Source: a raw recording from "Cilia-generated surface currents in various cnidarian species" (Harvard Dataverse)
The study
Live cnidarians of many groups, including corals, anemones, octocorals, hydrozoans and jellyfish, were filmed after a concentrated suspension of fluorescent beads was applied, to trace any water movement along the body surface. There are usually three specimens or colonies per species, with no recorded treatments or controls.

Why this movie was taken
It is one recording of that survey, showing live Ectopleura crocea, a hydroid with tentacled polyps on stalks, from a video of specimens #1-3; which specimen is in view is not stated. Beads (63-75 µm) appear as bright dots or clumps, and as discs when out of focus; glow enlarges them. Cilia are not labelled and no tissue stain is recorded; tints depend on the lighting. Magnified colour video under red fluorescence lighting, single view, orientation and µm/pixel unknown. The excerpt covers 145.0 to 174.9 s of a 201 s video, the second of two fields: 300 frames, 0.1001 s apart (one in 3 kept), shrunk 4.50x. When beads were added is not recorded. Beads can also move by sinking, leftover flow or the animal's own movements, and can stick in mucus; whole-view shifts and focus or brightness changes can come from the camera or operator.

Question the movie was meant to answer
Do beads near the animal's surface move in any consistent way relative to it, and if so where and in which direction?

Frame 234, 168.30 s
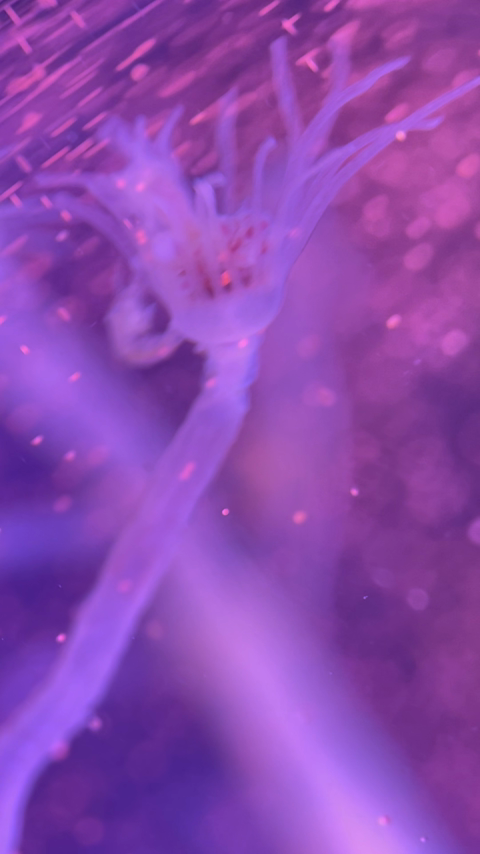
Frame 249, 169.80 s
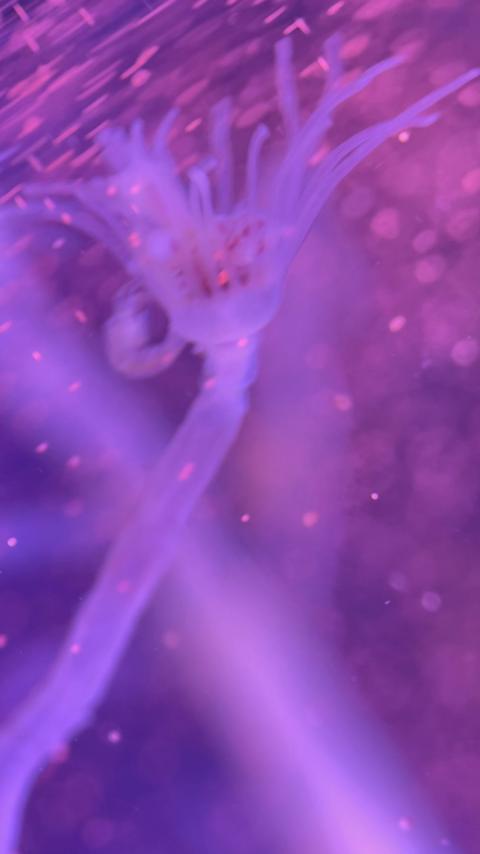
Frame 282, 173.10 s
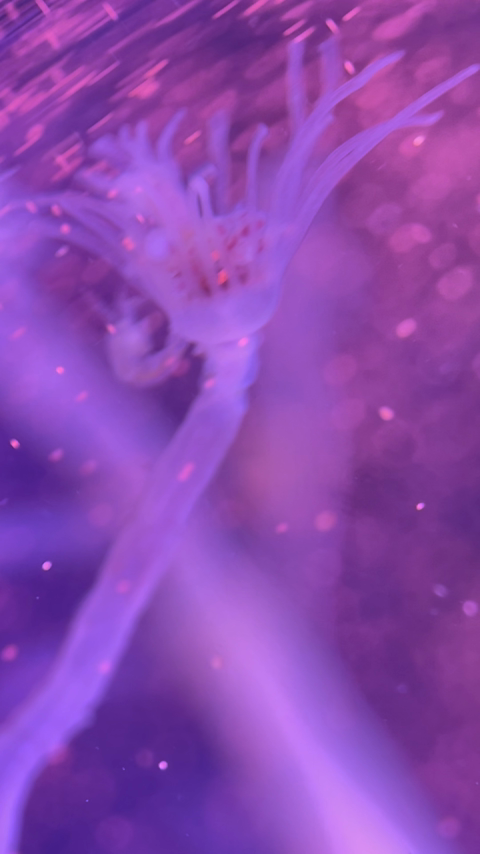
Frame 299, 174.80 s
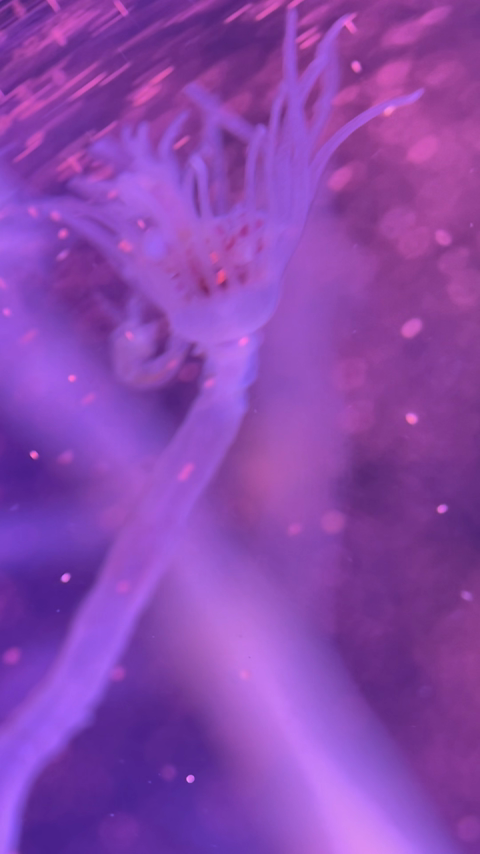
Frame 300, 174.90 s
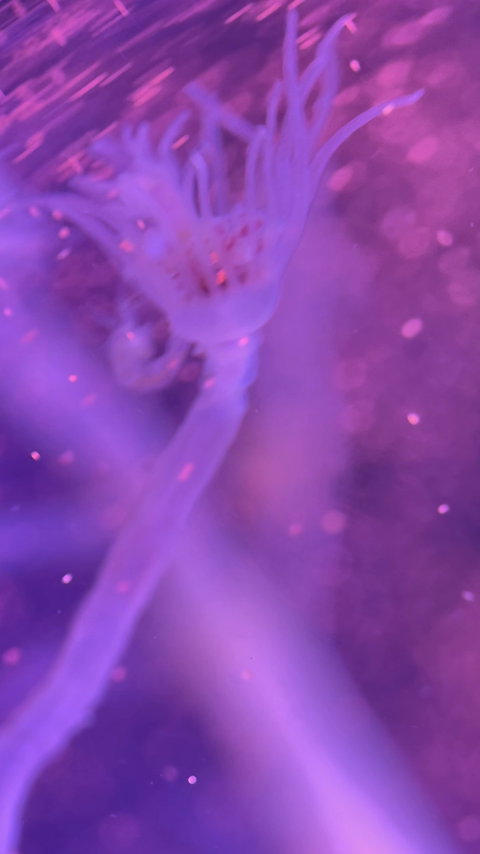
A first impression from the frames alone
A hooked animal living on the polyp repeatedly fans its fine tip appendages, roughly once a second. Seen: the body lifts, sags, curls into a tight hook by 159.0 s, partly opens and closes, then keeps its hooked lower body almost still from about 172 s. Meanwhile its tip projections spread, fold, spread, fold and reopen while nearby beads drift steadily inward. A row of short projections lines the inner side of the body. Established: caprellid amphipods cling to hydroids. Inference: the fanning is probably an epibiont's feeding, grooming or sensing movement within the polyp's feeding space, not hydroid behaviour. It is also an unlisted possible source of local water and bead movement in a survey meant to measure cnidarian-driven flow. Its identity and the beat rate over more than about three cycles are uncertain.

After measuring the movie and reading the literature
A tiny shrimp-like hitchhiker flicks its feelers
One small animal, most likely a skeleton shrimp or a related crustacean, clings to the hydroid's head and opened its slender tip appendages four times in the last three seconds, without a consistent effect on five tracked beads.

Two tests cannot be run here: the animal cannot be identified without sharper video, and the purpose of its movement cannot be told. What follows concerns one animal in one recording.

The hooked thing beside the crown is very probably not hydroid. Early on it is a nearly straight rod reaching from the crown base; later it sags and curls into a hook while its narrow end stays on the hydranth. Enhanced frames show a lengthwise yellow line, short inner projections, pointed claw-like parts below the head and slender appendages at the tip. This fits a small amphipod, most likely a caprellid; that is inference.

The fanning is real. The crown shifts by less than 1 px over the movie, while the appendages swing about 45 degrees in 0.4 s and fold again. Four openings are seen late in the excerpt, three complete and one still under way at the last frame, at intervals of about 1.2, 0.9 and at least 0.8 s. It is not a steady one-per-second beat: the appendages were folded for about 2.5 s beforehand, and earlier openings are irregular. The lower body is only roughly still; its edge shifts 5.5-8 px at 3 of 5 angles, perhaps partly because of a bead. The excerpt keeps one frame in three, so faster beats could be missed, but the swing from 278 to 285 is followed frame by frame.

Does it move the water? Five beads drifted at 4-11 px/s with at most 0.24 px of oscillation at 0.5-2 Hz. One of ten timing tests passed its null, on a bead over 100 px away; the nearest bead, about 40 px from the hinge, did not respond. A 1 px pulse would have shown in all five beads, a 0.5 px pulse only in three. In a simpler test three of five beads were just beyond the null, with mixed signs. So no consistent effect was found; weaker effects or effects right at the appendages remain possible.

The first field of the same video shows a blurred elongate body swinging from a stalk: a mobile passenger in 2 of 2 fields, but not independent evidence.

The source record and the paper passages read do not mention epibionts. The paper reports no surface currents in hydrozoans, which this does not challenge. Caprella equilibra has been collected from Ectopleura crocea, and caprellids are described as clinging by rear legs and catching drifting matter. This is an ordinary association, useful as a note that these recordings contain passengers.

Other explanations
1) Hydroid tissue (gonophore stalk, actinula, small polyp), about 0.04. For: it touches the hydranth; gonophores are present on a neighbouring head; tissue continuity cannot be excluded at this resolution. Against: claw-like parts, fast stiff appendage swings, repositioning about a narrow contact.
2) Passive flapping driven by oscillating water, about 0.03. Against: 5 beads show 0.5-2 Hz displacement of at most 0.24 px, while the appendage swings about 45 deg at a radius of 32-46 px. For: 3 of 5 beads have open-state speed correlations just beyond the shift null (-0.39 vs 0.37, -0.40 vs 0.37, +0.44 vs 0.36), but with mixed sign.
3) Other epibiont (nudibranch, polychaete, pycnogonid, tanaid), about 0.1 in total, overlapping the non-amphipod share. For: the row of projections alone could be cerata, parapodia or legs. Against nudibranch or polychaete: claw-like parts with rigid swinging appendages.
4) Artefact, about 0.01. Camera stable to under 1 px. Compression blocks affect frame 300 only in the frames viewed; 3 complete openings do not depend on it.

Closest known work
Nearest: PMC4849616 (opened in part), Caprella equilibra collected from bryozoans and the hydroid Ectopleura crocea, and caprellids described as ingesting copepods accidentally while filtering. Same host species and likely animal group; no appendage timing in the passages read. Left as new: only a short timed record of one unidentified animal's appendage openings on this host, which is an example and not a new phenomenon.
PMC6074802 (opened in part): caprellids most abundant on Obelia dichotoma among three habitats; filtering and scraping cited. Different hydroid.
PMC12006821 (opened in part): Caprellidae hold on with pereopods 5-7 and catch drifting matter; taxonomic work.
PMC13052214 (opened in part): caprellids live on hydroids among other substrates and swing the body in antagonism; a different behaviour.
PMC13111671 (opened in part): source paper, silent on epibionts in the passages read.

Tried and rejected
Clean 1 Hz rhythm: rejected. Bead motion locked to opening: 10 tests (5 beads, along and across track), 1 beyond its 95% shift null (bead 9 along), about what 10 tests can give by chance; the simpler open-state test had 3 of 5 just beyond null, mixed sign. Positive control on all 5 beads: an injected 1 px pulse along track gives r 0.93, 0.74, 0.51, 0.80, 0.89 (beads 2, 3, 11, 13, 9), above each null. At 0.5 px, beads 3 (0.35 vs 0.40) and 11 (0.17 vs 0.35) would miss it. Four of the 5 beads are 99-178 px from the appendage hinge, so only bead 3 tests the near field. Automatic tracks that jumped between targets were discarded. Phase-correlation drift of the lower body was unreliable; the radial edge was used instead and is also unreliable before frame 241. Excerpting: one frame in 3 was kept (10 Hz), so beats above about 5 Hz could be missed or aliased; full-rate video was not available. Fanning in the first field: too blurred. Open-PMC search found no timed record of caprellid fanning on a hydroid; two queries gave mostly unrelated papers.

